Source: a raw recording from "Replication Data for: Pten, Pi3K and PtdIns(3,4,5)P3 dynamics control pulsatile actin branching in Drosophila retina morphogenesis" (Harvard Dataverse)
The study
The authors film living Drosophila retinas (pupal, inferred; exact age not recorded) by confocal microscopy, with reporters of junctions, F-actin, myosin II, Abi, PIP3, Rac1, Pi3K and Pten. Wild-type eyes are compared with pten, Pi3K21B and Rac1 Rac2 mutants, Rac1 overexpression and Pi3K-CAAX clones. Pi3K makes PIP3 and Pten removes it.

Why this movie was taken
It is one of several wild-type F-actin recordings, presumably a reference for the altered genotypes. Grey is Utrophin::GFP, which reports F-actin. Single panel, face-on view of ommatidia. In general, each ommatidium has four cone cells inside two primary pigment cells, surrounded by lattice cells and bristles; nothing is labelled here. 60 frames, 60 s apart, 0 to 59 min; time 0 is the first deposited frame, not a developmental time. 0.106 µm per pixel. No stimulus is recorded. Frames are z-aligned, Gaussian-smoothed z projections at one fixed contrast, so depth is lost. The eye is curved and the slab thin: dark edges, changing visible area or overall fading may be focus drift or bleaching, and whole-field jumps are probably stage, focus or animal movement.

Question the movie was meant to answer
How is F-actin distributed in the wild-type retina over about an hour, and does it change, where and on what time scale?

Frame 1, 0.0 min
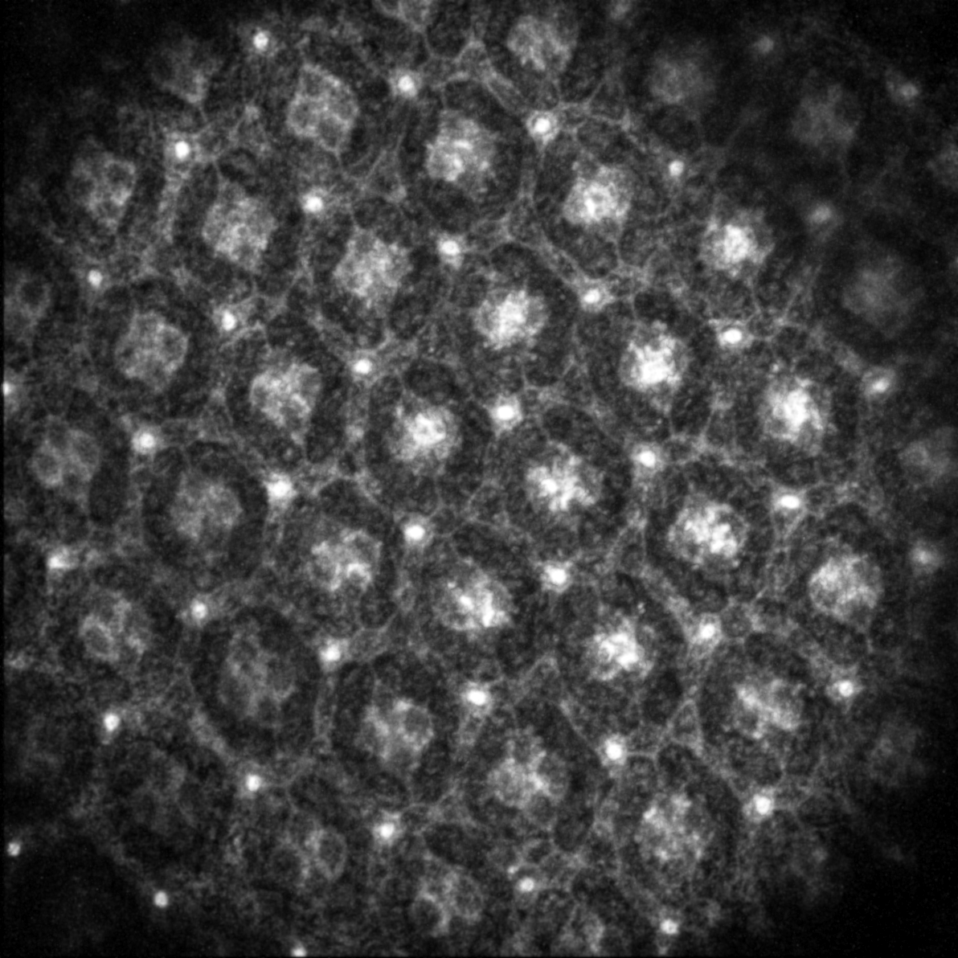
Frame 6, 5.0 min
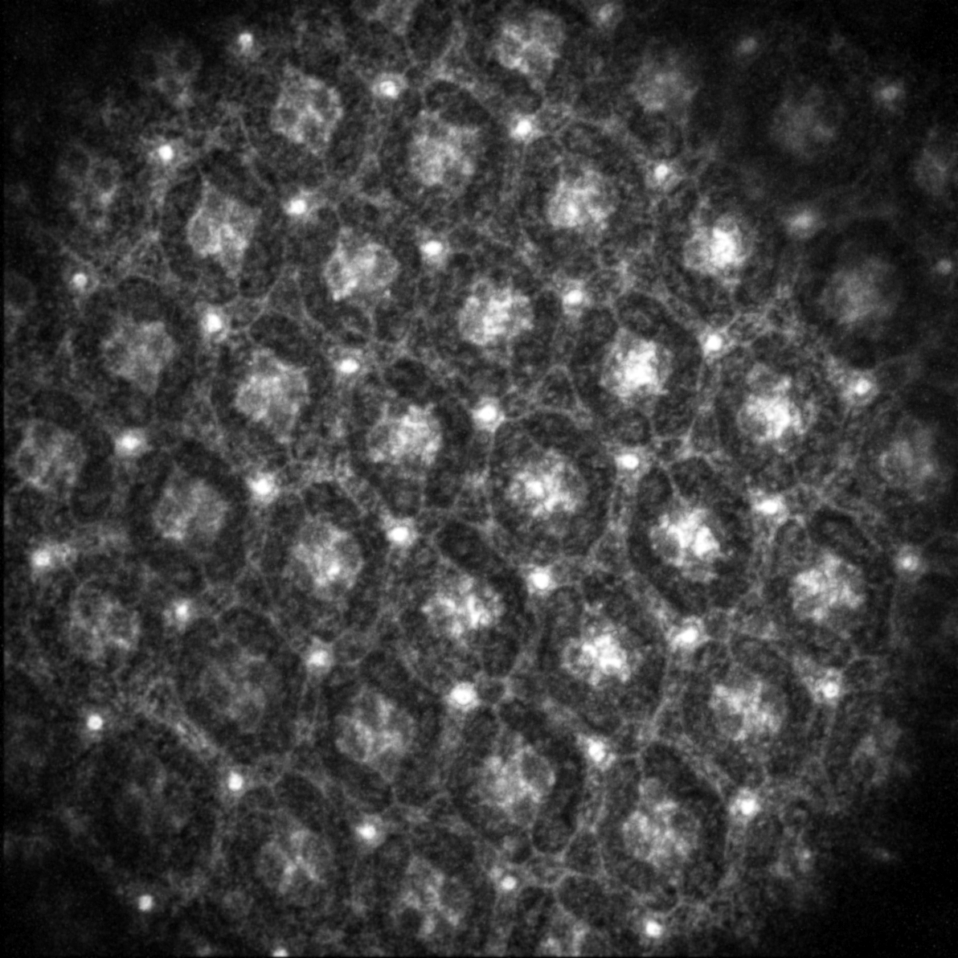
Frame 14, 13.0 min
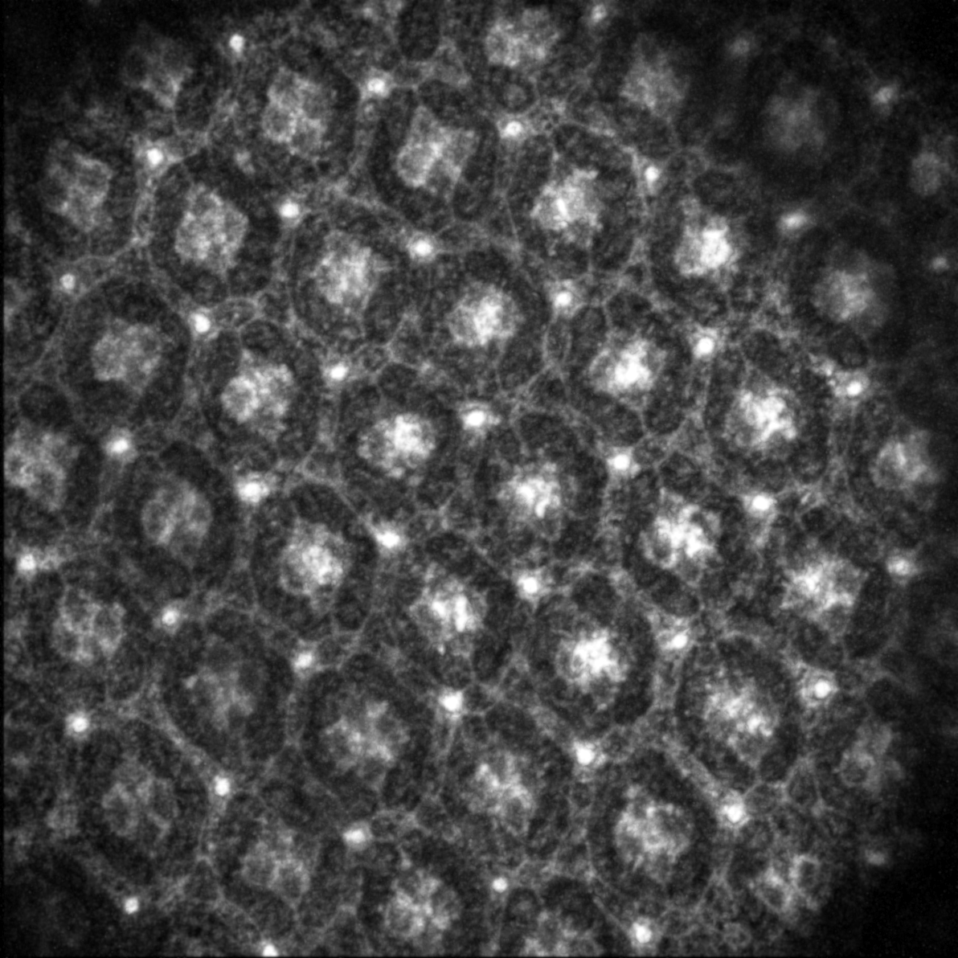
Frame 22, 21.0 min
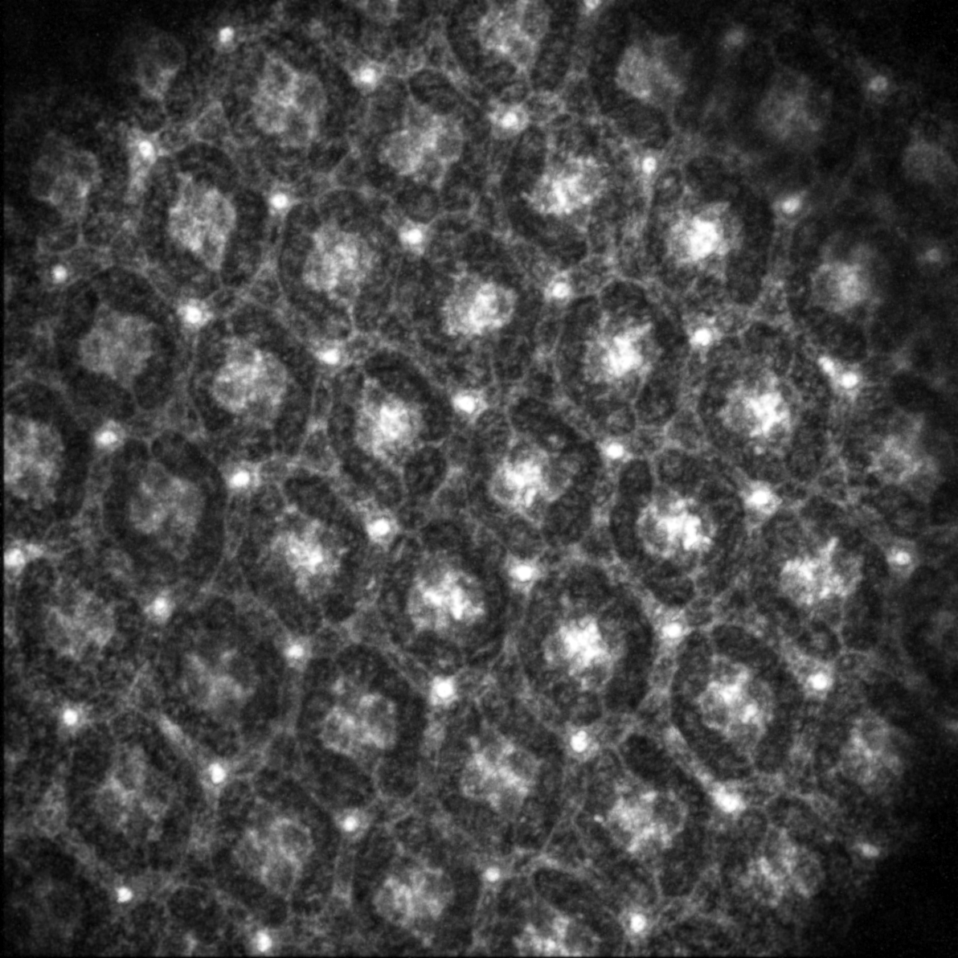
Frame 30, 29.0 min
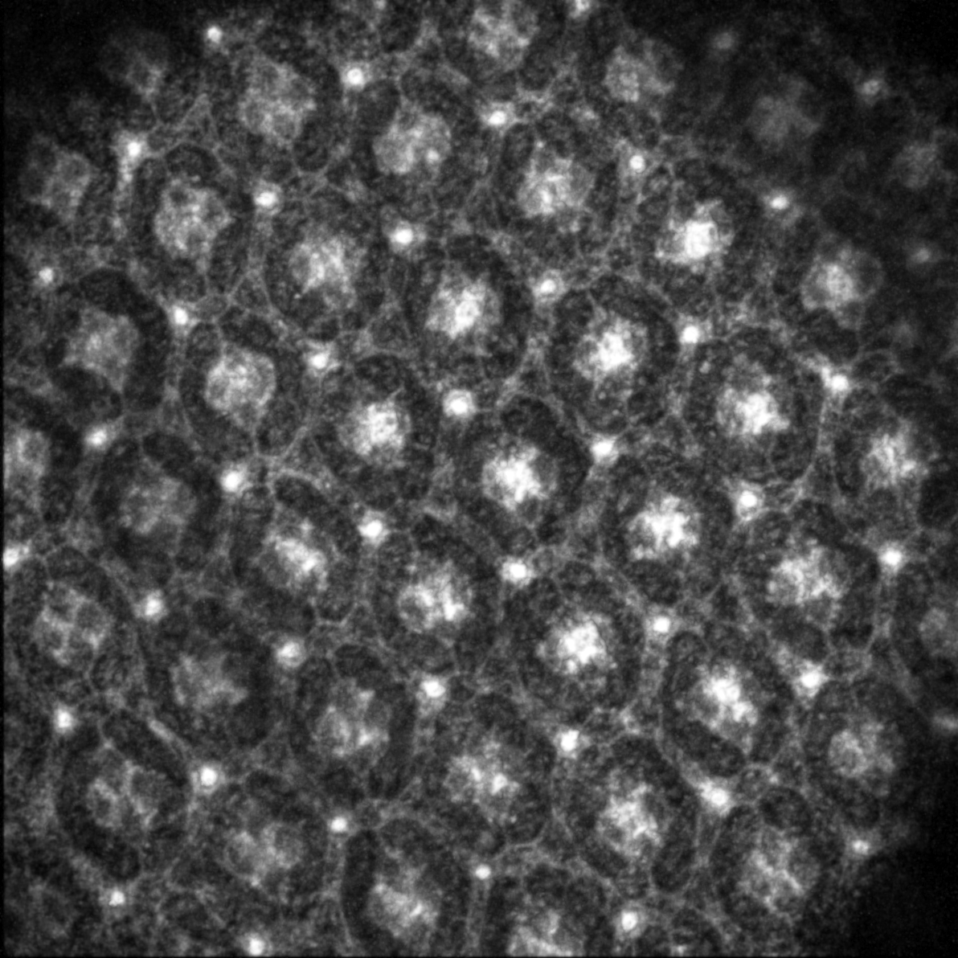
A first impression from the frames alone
Primary pigment cell F-actin returns to a sparse state about every 9 to 10 min, at different phases in different ommatidia. Seen in frames: the pigment cell ring alternates between dense speckle and a sparse, often sharply outlined state. My notes place one ommatidium's sparse phases near 3, 12, 22 and 32 min and another's near 7, 16, 26 and 35 min. Established: medioapical actomyosin pulses are reported in these cells (PMC12848579), so pulsing itself is not new. Inference: the long, similar interval and the lack of a shared phase suggest a slow oscillator in each cell or ommatidium. It was clear in about five of fourteen ommatidia followed, and not clear in a second wild-type recording, so generality is weak.

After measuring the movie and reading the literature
Pigment cell actin pulses near every 9.5 minutes
In one of two normal living fly eyes, the actin signal in the pigment cells that wrap each lens unit tended to rise and fall by a few per cent about every nine and a half minutes, and the two partner cells of a unit did not pulse fully in step.

The rhythm is clear in 1 of 2 wild-type eyes, so it is not shown to be a general property. The primary pigment cells, which wrap the four cone cells of each ommatidium, are already reported to have pulsing medial actomyosin (PMC12848579). The question is whether the 9-10 min return noted by the first reader is real.

In this eye it is. I outlined 46 pigment cells in 23 ommatidia. Their actin signal varies by 6.4%, well above pixel noise. The averaged spectrum has a narrow line at 9.5 min, z 11.6 against a 99.9% noise limit of 4.5. Autocorrelation returns near 9.5, 18.5 and 28 min, and phase persists across the hour (P=0.005). Single cells are weak: 18 of 46 pass in the chosen band, 3 of 46 in an unrestricted test. Simulated pulse trains fit best with interval variation of 10-20%; 30% or more fails. It is quasi-periodic rather than a strict clock.

Could the projection or averaging have made it? Averaging noise did not, since the same averaging gave no line in noise, cones, lattice or the other eyes, and the cone control would have shown a 2% rhythm. Shared focus or stage motion is unlikely: phases are scattered and removing common signal changes nothing. Projection remains a partial concern. Signal follows cell width and radial shift to some degree, and removing shift and stretch lowers the line from z 7.6 to 5.9 without abolishing it; those shape measures carry no line of their own. Apical height cannot be tested.

The first reading offered an oscillator in each cell or ommatidium. The two ends of one cell rise together (+0.26), but partners are uncorrelated (-0.01). Of 23 pairs, 9 are within 60 degrees; full locking is excluded, locking of about half the pairs is not firmly excluded. What cycles is mean signal; speckle contrast follows only faintly.

The second wild-type eye has similar fluctuation but no line, although an added 3% rhythm was recovered. Three altered genotypes also lack it, one eye each and one uninformative; no genetic conclusion follows.

Seen: a quasi-periodic signal in one eye. Untested: what generates it, whether myosin or PIP3 cycles with it, and whether stage or depth explains the difference between eyes. Beyond PMC12848579, a period and incomplete partner locking may be new, but the source paper and the JCB paper on coordinated retinal pulses could not be read and may contain them.

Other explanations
1. Cell-by-cell change of apical height or shape carrying actin through the projected slab: about 25%, overlaps with the favoured account. For: core signal correlates with threshold width (+0.38, partly the same measurement) and radial shift (+0.26); removing shift and stretch reduces the line. Against: width, stretch and shift have no line above limit (maximum z 1.8, 2.6, 2.4), and the line remains at z 5.9. Height itself cannot be tested in projections.
2. Irregular pulses with a refractory time: about 15%. For: trough CV 0.36, 3 of 46 cells unrestricted, movie 1. Against: simulated CV 0.3 or more fails.
3. Shared focus, stage or illumination oscillation: about 3%. Against: Rayleigh p 0.77, phases show no consistent trend with distance, sensitive cone control negative, common signal and motion regressed out.
4. Chance or selection in red noise: under 1%; z about 11.
5. One oscillator per ommatidium: full locking excluded. Locked pairs would give mean cos 0.64-0.90 and r 0.08-0.21; observed 0.20 and -0.02. Locking of about half the pairs (cos 0.15-0.64, r -0.01 to 0.14) is at the edge and NOT firmly excluded.

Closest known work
NEAREST OPENED: PMC12848579 (passages). Same: states that medial-apical actomyosin pulses in primary cells and is needed for cone cell shape, citing Blackie 2020, 2021 and Chan 2017. Left as possibly new: a period near 9.5 min and incomplete phase locking of partners; neither is in the passages read.
PMC8180261 (opened, passages): pulsatile apical-medial myosin in cone cells and contractile medial meshworks in primary pigment cells; no pigment-cell period in the passages read.
PMC5865161 (opened, passages): basal myosin oscillation in follicle cells, modelled period about 7 min, ROCK and myosin phosphatase. Same class and similar time scale; different tissue and surface.
PMC10737437 (NOT readable; title): 'Medioapical contractile pulses coordinated between cells regulate Drosophila eye morphogenesis'. Perhaps the closest of all and may already hold a period.
PMC5443664 (opened) and review PMC7043108 (opened): keyword search found no pigment-cell period.

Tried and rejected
- Fixed-radius ring kymographs: dominated by pigment-pigment contacts.
- Speckle contrast as readout: faint line.
- First tracker failed at jumps of the second wild-type eye; rebuilt with global registration.
- Claim of complete independence of partners: withdrawn; only full locking is excluded.
- Claim of a strict clock: withdrawn in favour of quasi-periodic.
- Fixed-pattern test (8.3 against 3.0): uninformative, since slow tissue structure raises it too.
- Genetic comparison: not made; one eye per genotype, differing pixel size and probably stage.

